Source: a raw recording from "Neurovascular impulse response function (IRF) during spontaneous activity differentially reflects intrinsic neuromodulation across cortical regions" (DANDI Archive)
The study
The authors image the dorsal cortex of awake, head-fixed mice with a wide-field microscope during spontaneous activity, recording neuronal calcium, a neuromodulator sensor (norepinephrine or acetylcholine) and hemoglobin together, with pupil size, whisking and body movement. They ask whether the coupling between neuronal activity and blood vessels depends on neuromodulation and arousal, and differs across cortical regions.

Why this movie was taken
It is one recording of many, an excerpt not chosen for what it shows. Female Thy1-jRGECO1a mouse with GRAB-ACh; no stimulus. One hemisphere, front up, midline at right. Four simultaneous panels of the same field, brighter meaning more, left to right: calcium (jRGECO1a dF/F), acetylcholine (GRAB-ACh dF/F), total hemoglobin change (blood volume), deoxyhemoglobin change. The clip runs 0 to 37.2 s, 187 frames about 0.2 s apart, each averaging two 10 Hz frames. Processed change from baseline, smoothed, fixed grey scale per panel; black is outside the brain mask. Single cells are not resolved; scale not recorded. In panels 1-2, vessel outlines or dimming can be artefacts. Recorded pupil diameter (run median 0.25) is 0.32-0.38 until about 6 s, 0.45-0.51 at about 6-15 s, then falls to about 0.2 by 30 s; whisking stays low (at most 0.18 of run maximum, near 6 s).

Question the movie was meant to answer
How do calcium, acetylcholine, blood volume and deoxyhemoglobin vary over the cortex and in time, and are they related to one another or to pupil size?

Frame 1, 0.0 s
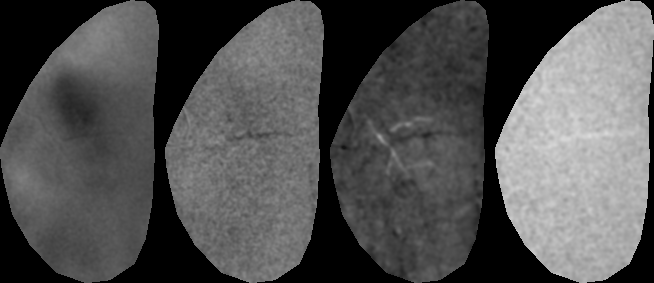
The system is the dorsal cortex of an awake mouse, one hemisphere, where neurons, cholinergic input and blood vessels interact. jRGECO1a under Thy1 reports summed calcium in excitatory, mostly pyramidal neurons, and GRAB-ACh reports acetylcholine released largely by basal forebrain axons. In other work, local activity dilates arterioles within a second or two, raising blood volume and washing out deoxyhemoglobin, while acetylcholine rises with arousal and pupil dilation. The recording asks how tightly these are linked, and where, without a stimulus.

At this moment the cortex appears poorly perfused relative to baseline: total hemoglobin is low over most of the hemisphere while deoxyhemoglobin is high nearly everywhere, as expected when vessels are narrowed and flow is reduced. A few branching surface vessels hold more blood than the tissue around them. A transverse vessel with high deoxyhemoglobin is probably a vein; its dark trace in the acetylcholine panel is likely absorption by blood. Neuronal activity is regional, with a strongly quiet anterolateral patch, probably sensorimotor cortex, and higher calcium frontally and posterolaterally. Acetylcholine is intermediate and nearly uniform, although the pupil is already above its median. The blood signals do not mirror the calcium patch, perhaps because they reflect earlier activity or brain-wide vascular tone.

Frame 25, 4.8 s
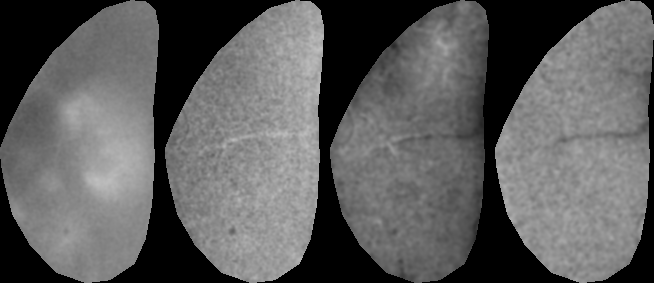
The cortex moves from scattered, shifting activity to a broad activation accompanied by better oxygenation. A first hemisphere-wide burst comes at 0.6 s: calcium rises by about 2% within 0.2 s, most in posteromedial cortex, and acetylcholine steps up with it. Central and posteromedial tissue then gains roughly 1 uM of blood by 1.2-1.4 s, and deoxyhemoglobin dips near 1.6 s, so even this brief burst is followed by hyperemia and washout. Calcium later rises in different regions in turn: posterolaterally by about 2-3 s, then frontally and laterally at 4.0 s, and from 4.6 s in the formerly quiet sensorimotor patch and medial-parietal cortex, while lateral cortex subsides. This could be a spreading wave or sequential recruitment of connected areas.

Frontal blood volume rises by 4.8 s, within a second of its calcium peak, which fits local arteriolar dilation. Deoxyhemoglobin, after recovering, falls across the hemisphere from about 4.2 s, including in the transverse vein. That uniformity suggests a shared flow increase rather than purely local coupling.

Acetylcholine sags centrally after the first burst, then rises widely from 4.2 to 4.8 s, most anteromedially, before the larger pupil dilation. The vein's reversal from dark to light in GRAB-ACh mirrors deoxyhemoglobin, so part of this rise may be residual blood absorption.

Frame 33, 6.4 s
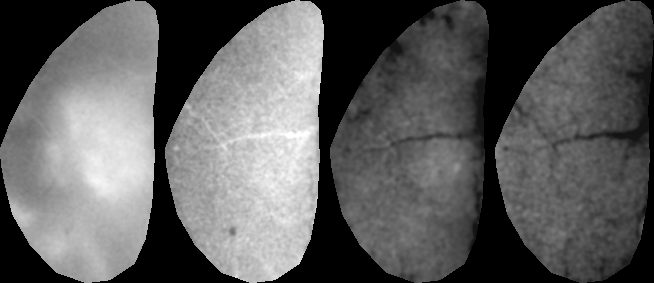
The cortex enters a brief arousal-like state, with acetylcholine rising almost everywhere while blood vessels respond more regionally. GRAB-ACh climbs steeply from 5.0 to 5.4 s, just before the larger pupil dilation, and is strongest medially. It also rises where blood volume increases, so cholinergic release is likely, though the bright veins still suggest absorption artefact.

Excitatory neurons in a lateral patch join the medial-parietal activity at 5.2-5.8 s, while central calcium holds at about 5-6% rather than moving away. Central cortex then activates together at 6.4 s, around the time of the slight whisking; frontal cortex participates less. The medial-parietal area active at 4.8-5.0 s stands out in blood volume by 5.6-6.2 s, a lag fitting local arteriolar dilation. An oblique vessel, probably a pial artery, transiently gains blood first. Frontal blood volume meanwhile falls.

Deoxyhemoglobin drops across the hemisphere to about 5.8 s, most deeply in the draining vein, then partly recovers, suggesting shared washout by faster flow. Blood volume has not yet matched the 6.4 s calcium surge.

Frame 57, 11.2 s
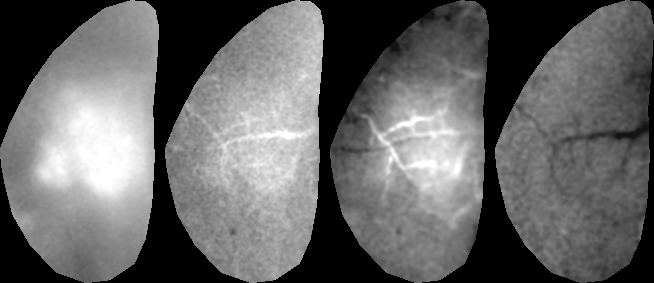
The arteries now answer the calcium surge with strong functional hyperemia. Central cortical neurons stay active from 6.4 s at a roughly steady plateau near 10-11%, and a branching tree, faint at 7.2 s, fills sharply by 8.0 s and peaks near 9 s, a lag of about 1.5-2 s. Its trunk enters from the lateral side and its branches reach medially over the active cortex, so these are probably dilating middle cerebral artery branches. Posterior cortex, where calcium rises to over 7% near 7.0 s, fills at 8.2-9.0 s with a similar lag, while the frontal pole, with low calcium, gains little.

Deoxyhemoglobin rises from 6.4 to 7.4 s while frontal and lateral blood volume sinks, so oxygen use may briefly outpace supply. It then falls to its deepest near 9.6 s, most strongly in the draining vein, as fresh blood washes through. Both blood signals then fluctuate: blood volume dips near 10.2 s and is back near its peak over central cortex at 11.0 s, beside calcium that is still high. At the top of the range calcium is clipped, so a later maximum cannot be ranked against earlier ones.

Acetylcholine stays raised, most over central and medial cortex, under a dilated pupil. Its brief dips, as at 8.0 s, are similar in size to others along the plateau. Vessel-shaped traces make absorption a plausible contributor.

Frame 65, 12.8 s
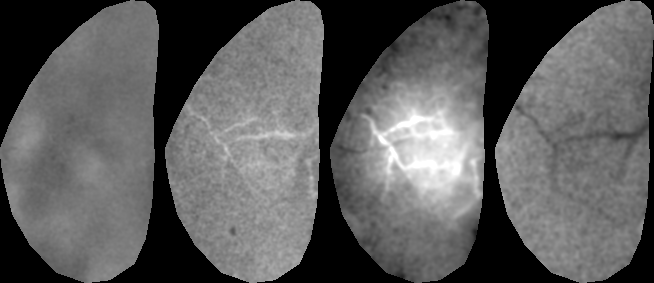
The cortex separates fast neuronal activity from slow hyperemia: excitatory neurons fall quiet while their territory is still full of blood. Central calcium stays near its plateau to 11.8 s, then drops from about 10% to 3.5% by 12.4 s and to near 1% by 12.8 s. Lateral-edge neurons fade last, leaving weak patches there and centrally. Blood volume dips near 11.8 s and climbs again to 12.6-12.8 s by about 1 uM in frontal and posterior cortex as well as in the central territory. This is therefore a shared rise laid over a lasting local hyperemia, not a new response, and central volume returns to about its 9.0 and 11.0 s level. The local excess outlives the activity that evoked it, as neurovascular coupling with a lag of more than a second predicts.

Deoxyhemoglobin stays low to about 11.8 s, especially in the medial draining vein, then recovers across the hemisphere by 12.2 s and dips only slightly afterwards. Its uniformity does not follow the focal blood pattern, so shared flow or oxygen extraction probably contributes.

Acetylcholine stays high to 12.0 s and then declines together with calcium while the pupil remains large, so it follows cortical activity more closely than pupil size at this moment. GRAB-ACh traces along vessels still suggest residual absorption.

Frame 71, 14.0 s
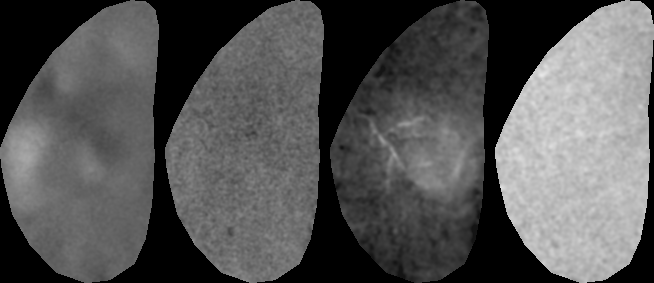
The hyperemia now ends: with excitatory neurons quiet, the supply vessels probably regain tone and flow falls. Blood volume drains steadily from 13.0 s, about 1-1.5 s after the calcium collapse, lingering in the lateral arterial trunk and the formerly active posteromedial tissue. Frontal and posterior cortex also lose volume, so a brain-wide constriction probably adds to the local recovery.

Deoxyhemoglobin rises slowly to 13.4 s, then steeply and almost uniformly by 14.0 s, as expected when slower flow lets tissue extract more oxygen per unit of blood. The transverse vein stays oxygen-rich longest, and its low-deoxyhemoglobin segment shortens toward the midline, consistent with the last well-oxygenated blood draining medially.

Acetylcholine declines broadly while the pupil is still large, perhaps leading its later constriction, although the fading vein trace in GRAB-ACh shows some hemoglobin contamination. Calcium stays low along an anterolateral-to-central band, but a lateral patch, with a weaker central one, reactivates by 14.0 s without visible hyperemia yet.

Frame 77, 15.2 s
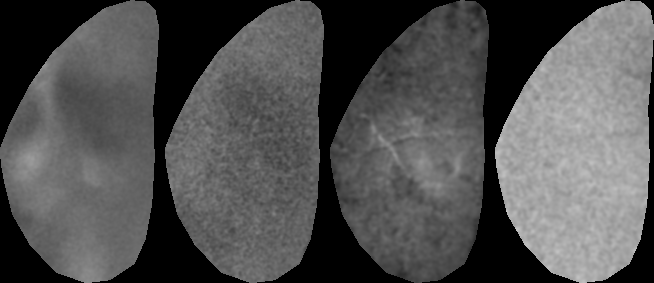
The cortex passes through a brief oxygen-poor trough and begins to reoxygenate while local hyperemia subsides. Deoxyhemoglobin peaks near 14.2-14.4 s. The transverse vein, oxygen-rich until 14.0 s, now stands out as deoxygenated, strongest at 14.4 s, as expected when blood drained from slow-flowing tissue reaches it. Deoxyhemoglobin then falls everywhere by 15.0-15.2 s. Frontal, lateral and posterior cortex regain blood volume as the central territory drains, so flow probably recovers through shared vascular tone; the earlier widespread volume loss was thus transient.

Excitatory neurons offer no matching global burst. The lateral patch fades by 14.4 s, anterolateral cortex falls quieter, and weak lateral and posterior activity returns by 15.2 s. Lateral blood volume rises only along with its surroundings, so the 14.0 s patch evokes no distinct hyperemia.

Acetylcholine falls further by 14.6 s, most centrally and medially, before the recorded pupil constriction. The dark vein in GRAB-ACh is absorption and vanishes with the deoxyhemoglobin trace, but the broad low persists, favouring a real decline in release.

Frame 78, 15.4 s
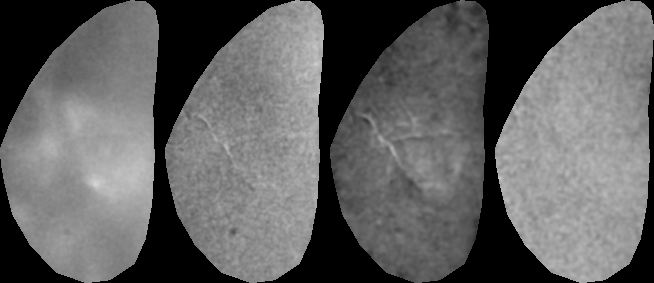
Excitatory neurons across the hemisphere abruptly activate together, ending the quiet period. Within 0.2 s calcium rises by about 2.5% on average, over central and posteromedial cortex, sharpest in a small focus where a weak patch already stood, and a second patch appears at the edge of the previously silent anterolateral territory. Frontal cortex joins only modestly. This speed and breadth, like the burst at 0.6 s, suggest a shared drive, perhaps thalamic or arousal-related, recruiting connected areas.

Acetylcholine rises in the same step by about 1.3%, most anteromedially rather than where calcium is strongest, so a cholinergic pulse is laid over the preceding low; one frame cannot show whether it will last. Neurons and cholinergic axons may share an arousal input, although the pupil is at or near the end of its large phase.

The lateral arterial trunk gains contrast in blood volume too early to be the usual delayed response to this burst; slight brain motion or earlier activity could explain it. Its bright outline in GRAB-ACh is probably imperfect blood correction, but the broad rise extends well beyond it. Deoxyhemoglobin slips only slightly lower, so absorption cannot account for the broad acetylcholine step, and tissue hyperemia has yet to follow.

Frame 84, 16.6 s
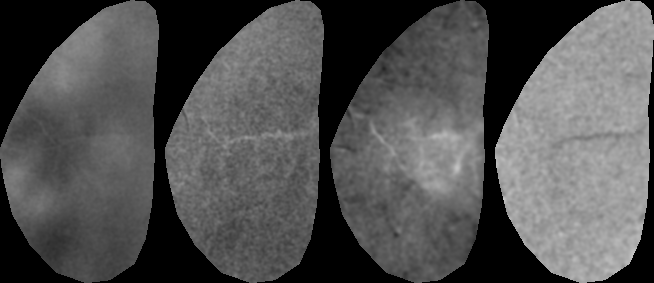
Cortical activity breaks up into a moving sequence, while the burst's central territory receives its blood. The posteromedial calcium focus persists to 15.8 s, then fades as excitatory neurons along the lateral edge activate, peaking at 16.0 s. That band separates into frontal and posterolateral patches by 16.4-16.6 s, leaving a quiet lateral-central gap; a travelling wave or sequential recruitment through connected areas could explain this.

Blood volume rises first in the arterial branches at 15.6-15.8 s, then diffusely through central and posteromedial tissue, fullest at 16.0-16.2 s and still raised at 16.6 s, as the lateral trunk fades. The match to the 15.4 s calcium territory and the lag of less than a second fit arteriolar dilation followed by capillary filling. The later lateral and frontal activity has no clear hyperemia yet. Tissue deoxyhemoglobin barely changes, but the transverse vein becomes oxygen-richer, suggesting faster outflow.

Most of the GRAB-ACh step is gone by 15.6 s, and the signal then drifts lower, especially centrally and posteriorly, so the 15.4 s pulse only interrupts a cholinergic withdrawal that accompanies the shrinking pupil. The bright vein remains absorption artefact.

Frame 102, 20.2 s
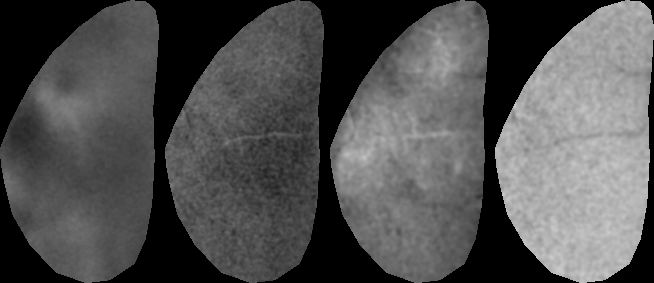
The cortex shifts from a central to a lateral-frontal pattern of activity as arousal wanes, and blood supply follows. Excitatory neurons reactivate frontally from 17.0 s and fire along the lateral edge in separate bursts, near 17.4 s and 18.0-18.4 s, the last a strong band. The band falls silent at 18.6-18.8 s, then returns at 19.0 s and reaches about 10% at the lateral edge by 19.4 s, with weaker frontal activity alongside. By 20.0-20.2 s it has collapsed into marked quiet, leaving weaker activity anteromedial to it. A quiet anterolateral wedge separates the two active territories for much of this time, so linked networks, or a wave within the lateral one, are plausible.

Central hyperemia drains after 17.2 s. Frontal and then lateral tissue gain volume, lateral clearly by 20.2 s, about a second after its largest burst and as its neurons fall silent, consistent with neurovascular delay. Yet tissue deoxyhemoglobin rises slightly and uniformly, so local supply produces no visible washout; only the transverse vein turns relatively oxygen-rich again from 19.0 s.

GRAB-ACh falls most medially and centrally, and stays higher laterally and frontally until about 19.6 s. Even the largest lateral burst brings no matching hemisphere-wide acetylcholine step, so local excitation alone does not evoke one. Cholinergic withdrawal as the pupil shrinks therefore appears regional, though the vein's trace shows blood contamination persists.

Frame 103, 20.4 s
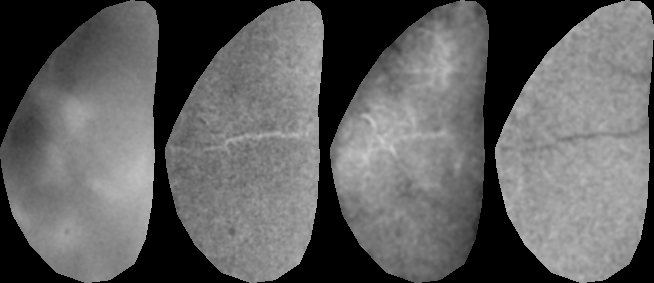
Excitatory neurons over central, medial and posterior cortex activate together within 0.2 s, ending the lateral-frontal pattern. Calcium rises most in posteromedial cortex beside the midline, while the lateral edge stays quiet and frontal cortex barely joins. This resembles the 15.4 s burst, so a shared thalamic or arousal-related drive may be recurring in the same network.

GRAB-ACh also rises across the hemisphere by about 1.6%, including the medial region where it was lowest, with the same medial weighting as at 15.4 s. A brief cholinergic pulse probably interrupts the withdrawal as the pupil shrinks; in other awake mice, basal forebrain axons rise sharply even at small facial movements [PMC10238096]. A posterior spot that responds weakly stands out in both fluorescence panels only because its surroundings brighten. The stronger vein trace and the simultaneous fall in deoxyhemoglobin still leave room for absorption or slight brain motion to enlarge the step.

Lateral and frontal arterial branches stand out in blood volume, and deoxyhemoglobin falls almost uniformly, especially in the transverse vein. This is too early to be hyperemia from the new burst; supply following the earlier lateral activity, with shared flow or an artefact, is likelier. Posteromedial tissue shows no blood-volume response yet.

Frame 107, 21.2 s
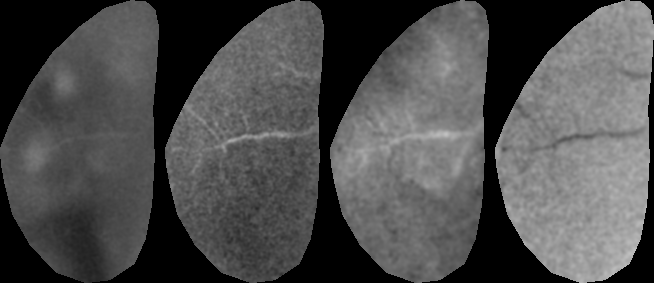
The 20.4 s burst collapses and excitatory activity breaks into small, moving patches, while oxygen-rich blood reaches the draining veins. Calcium falls across central and medial cortex by 20.6 s, then appears frontally and laterally from 20.8 s. The frontal patch fades by 21.2 s, as the lateral one shifts posteromedially and a small anterolateral focus persists. Posterior cortex, probably visual, becomes deeply quiet. Travelling activity or sequential recruitment could explain this order.

Blood volume peaks near 20.8 s and then drains from lateral and frontal tissue, but a posteromedial territory behind the transverse vein stands out by 21.2 s. It overlaps the burst's strongest calcium, so early hyperemia is plausible. Deoxyhemoglobin drops in the transverse vein, its lateral tributaries and a frontal vein while tissue falls only slightly, as expected if washout from earlier lateral-frontal hyperemia is draining.

GRAB-ACh drops by 20.6 s and sinks furthest posteriorly, so the 20.4 s rise was a pulse of about one frame on a continuing withdrawal. Optical crosstalk from the red calcium indicator, estimated elsewhere at 3-9% of this signal [PMC11177117], is too small to make the whole pulse, but a shared optical or motion step is not excluded. Strengthening vein traces show blood contamination.

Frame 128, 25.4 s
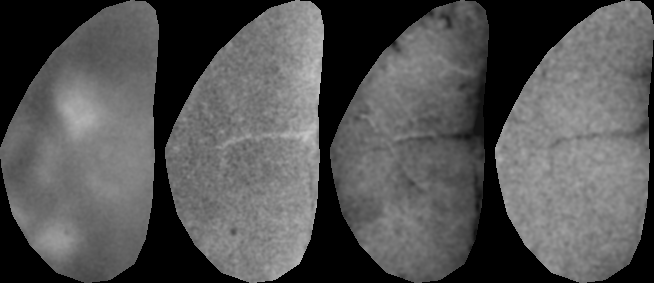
Quiet neurons now draw down their own blood supply, before a new activation sweeps in from frontolateral cortex. Excitatory cells in the anterolateral-to-central patch, probably sensorimotor, fall deeply silent at 22.0-22.6 s while medial-frontal and lateral patches activate. Blood volume sinks in nearly the same patch at 23.2-24.0 s, so neurovascular coupling seems to work in both directions, with a lag of 1-2 s. The posteromedial hyperemia persists to about 22.6 s and then fades, supporting a response to the 20.4 s burst.

Deoxyhemoglobin rises almost uniformly by 22.0 s, stays high through 24.0 s and hides the transverse vein, consistent with slower flow, then falls by 25.4 s.

Calcium surges frontolaterally at 24.8 s, without any acetylcholine change in that frame; by 25.4 s the peak lies in the formerly silent patch, suggesting a travelling wave or sequential recruitment, while central cortex rises broadly.

GRAB-ACh stays lowest medially until 24.8 s, fitting cholinergic withdrawal, then climbs everywhere in steps from 25.0 to 25.4 s as the wider cortex activates. This may be release, but deoxyhemoglobin falls in parallel, so absorption can add to it, and the suddenly low midline strip and dark vein in blood volume suggest brain motion contributes.

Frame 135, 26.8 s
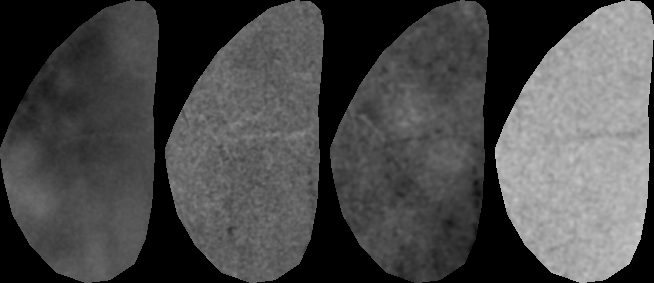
The cortex burns through this activation in about a second, then falls into quiet and an oxygen-poor trough. Excitatory neurons in the anterolateral, probably sensorimotor, patch hold their activity to 25.8 s, alongside a posterolateral patch, then both fade. Activity lingers along the lateral edge and slips posteriorly by 26.8 s, while anterolateral cortex goes deeply silent.

Blood volume rises over the hemisphere at 25.6-25.8 s, with arterial branches and the transverse vein standing out. The jump is too fast and widespread for local hyperemia alone, and the midline strip's disappearance suggests motion at 25.4 s. Volume then drains, but tissue beneath the former sensorimotor focus and in central cortex stays fuller at 26.8 s, fitting coupling delayed by about 1 s.

The transverse vein is oxygen-richest at 26.0-26.4 s; deoxyhemoglobin then climbs almost uniformly, probably as flow slows. GRAB-ACh stays raised to about 26.2 s, apart from a one-frame dip at 25.8 s, and then declines broadly, so the rise lasts more than a second. The recorded pupil and whisking means increase slightly here (pupil 0.25 to 0.28), so a small arousal with real release is plausible. Its bright vessels at 26.0 s mirror deoxyhemoglobin, indicating some absorption.

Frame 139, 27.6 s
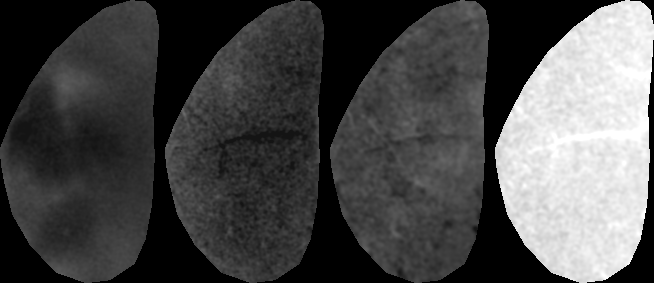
The cortex sinks deeper into an oxygen-poor state as neuronal activity shrinks to brief local events. Deoxyhemoglobin climbs almost uniformly throughout, and the transverse vein lags: it is oxygen-richer than tissue at 26.8 s, indistinguishable at 27.0-27.2 s, then strikingly deoxygenated from 27.4 s, along with a lateral tributary and a frontomedial vein. That order fits slower flow, with tissue extracting more oxygen before the blood drains medially.

Blood volume stays low as the central and sensorimotor hyperemia fades, leaving a flatter distribution by 27.6 s, so constriction or lost supply is likelier than increased consumption.

Excitatory neurons fire in a small anterolateral focus at 27.0 s, then in frontal and lateral cortex at 27.4 s, and again anterolaterally at 27.6 s, while lateral-central and posterior cortex fall quiet. No distinct hyperemia follows yet.

GRAB-ACh falls most medially and posteriorly, consistent with cholinergic withdrawal as the pupil constricts, although rising deoxyhemoglobin may exaggerate it. Faint GRAB-ACh patches match the calcium foci: local release or optical crosstalk.

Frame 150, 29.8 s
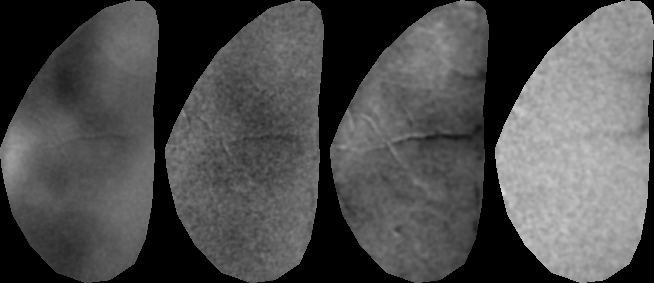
The cortex climbs out of its oxygen-poor trough while excitatory activity returns as a strong lateral-frontal pattern. Anterolateral neurons fall silent at 28.0 s, then frontolateral cortex activates at 28.4 s. The lateral edge, deeply quiet at that moment, reverses to intense calcium by 28.8 s alongside a frontomedial patch. The lateral burst switches off at 29.2 s, returns as strongly at 29.4 s, then weakens by 29.8 s as central and medial calcium rises. Brief repeated bursts in one network, with sequential recruitment of the others, fit this order better than a single travelling wave.

Frontal blood volume rises by 29.0-29.4 s, about a second after local calcium, and lateral volume more modestly, fitting neurovascular coupling. Deoxyhemoglobin peaks near 27.8-28.2 s and falls nearly everywhere afterwards, before the lateral burst, so shared flow recovery probably dominates. The transverse vein keeps its excess to about 29.6 s and loses it by 29.8 s, as expected if the vein receives the change after the tissue.

GRAB-ACh reaches its low near 28.2-28.4 s, deepest centrally and medially, consistent with withdrawal as the pupil constricts, although the deoxyhemoglobin peak probably deepens it. Its hemisphere-wide rise at 29.6-29.8 s has no reported pupil dilation, and sudden paired vessel edges suggest brain motion, so renewed release is uncertain.

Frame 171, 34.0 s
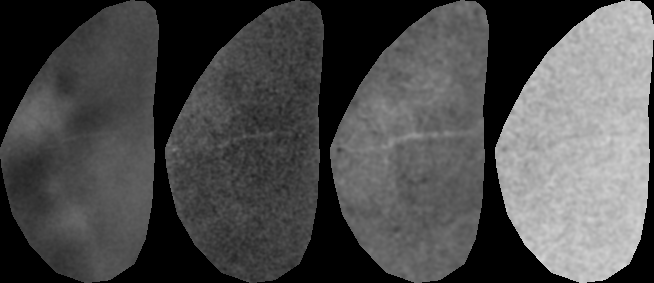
The cortex goes through another full cycle of oxygenation and oxygen depletion while excitatory activity stays in local, moving patches. Calcium leaves the lateral edge for a sensorimotor focus at 30.0 s, strongest near 30.6 s, then appears posteriorly at 31.2 s and weakens widely by 32.0 s. A brief lateral burst follows at 32.2 s. At 33.2 s an active arc borders a silent lateral patch; by 34.0 s anterolateral activity persists while the quiet extends posteriorly.

Blood volume first surges to a peak at 30.6 s over nearly the whole hemisphere, most frontally and medially, then drops everywhere by 32.0 s and recovers, most laterally and anterolaterally. Deoxyhemoglobin is lowest at 30.8-31.0 s and highest near 32.8 s. The transverse vein becomes oxygen-rich, then strongly deoxygenated with a lateral tributary, and loses its excess by 34.0 s. Neurovascular coupling to the activity near 30.0 s may contribute, but the breadth of these recurring swings suggests shared vasomotion or arousal-linked flow.

GRAB-ACh peaks at 30.0 s and stays raised to about 31.4 s while recorded whisking increases slightly (0.06 to 0.12), so the 29.8 s rise was not just momentary motion, although absorption could still inflate it. It then sinks medially and remains low at 34.0 s despite reoxygenation, favouring genuinely low release with the small pupil.

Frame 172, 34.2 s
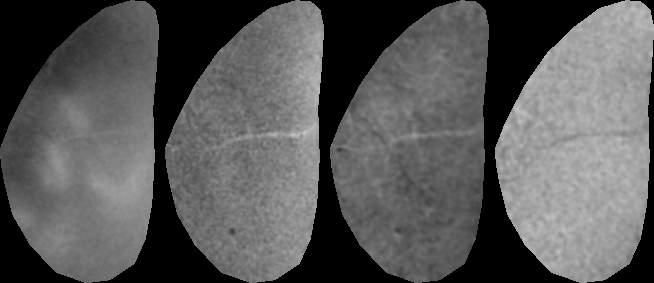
Excitatory neurons switch territory within 0.2 s: the anterolateral-edge activity collapses into a quiet frontolateral band, while two lateral-central patches and a posteromedial area beside the midline activate together. One patch lies at the margin of the lateral region that was silent at 34.0 s. Such separated foci suggest sequential recruitment of linked areas or a shared drive, as at 15.4 and 20.4 s, rather than a single wavefront.

GRAB-ACh jumps across the whole hemisphere by about 1.7%, most along the medial edge, repeating the layout of the earlier steps, so a brief cholinergic pulse probably interrupts the low release. The weakly responding posterior spot reappears simply because its surroundings brighten. The vein trace sharpens, so imperfect blood correction, and perhaps motion, could still enlarge the step.

Deoxyhemoglobin falls almost uniformly by about 0.8 uM and the transverse vein becomes oxygen-richer, while blood volume hardly changes. That is not functional hyperemia; the new calcium foci have had no time to evoke it. Deoxyhemoglobin was already falling, so a shared flow recovery continues, but its larger step in the same frame as both fluorescence signals makes a purely vascular explanation unlikely.

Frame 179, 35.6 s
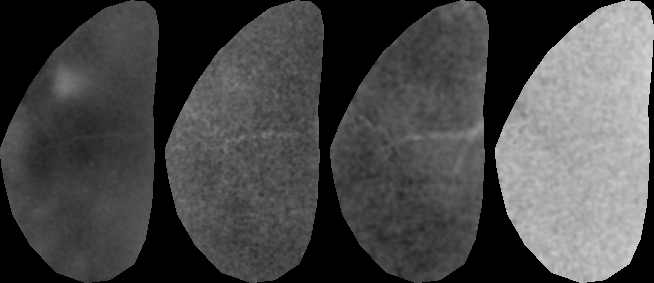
The cortex passes from a short hyperemia into another oxygen-poor phase while excitatory activity contracts to a recurring sensorimotor focus. The scattered 34.2 s activity fades by 34.6 s, but anterolateral neurons stay active and peak at 34.8 s. Their focus fades at 35.0 s, returns at 35.2 s, weakens by 35.4 s and re-forms in miniature by 35.6 s as the lateral edge activates. Posterior cortex, probably visual, falls deeply silent from 34.8 s, and central cortex follows by 35.4 s.

Blood volume rises over the hemisphere by 34.8-35.0 s, most through central, sensorimotor and posteromedial tissue, a plausible delayed response to the 34.2 s activity, then falls widely, lowest posterolaterally. The preceding posterior silence may contribute. Deoxyhemoglobin is lowest near 35.0 s, then rises almost uniformly at 35.4-35.6 s and the transverse vein loses its oxygen-rich contrast, suggesting a shared slowing of flow despite the active focus.

GRAB-ACh stays partly raised to 34.6 s and then declines over about a second, so the 34.2 s jump was not sustained release. Its posterior low at 34.8-35.4 s matches silent neurons: locally low acetylcholine or optical crosstalk.

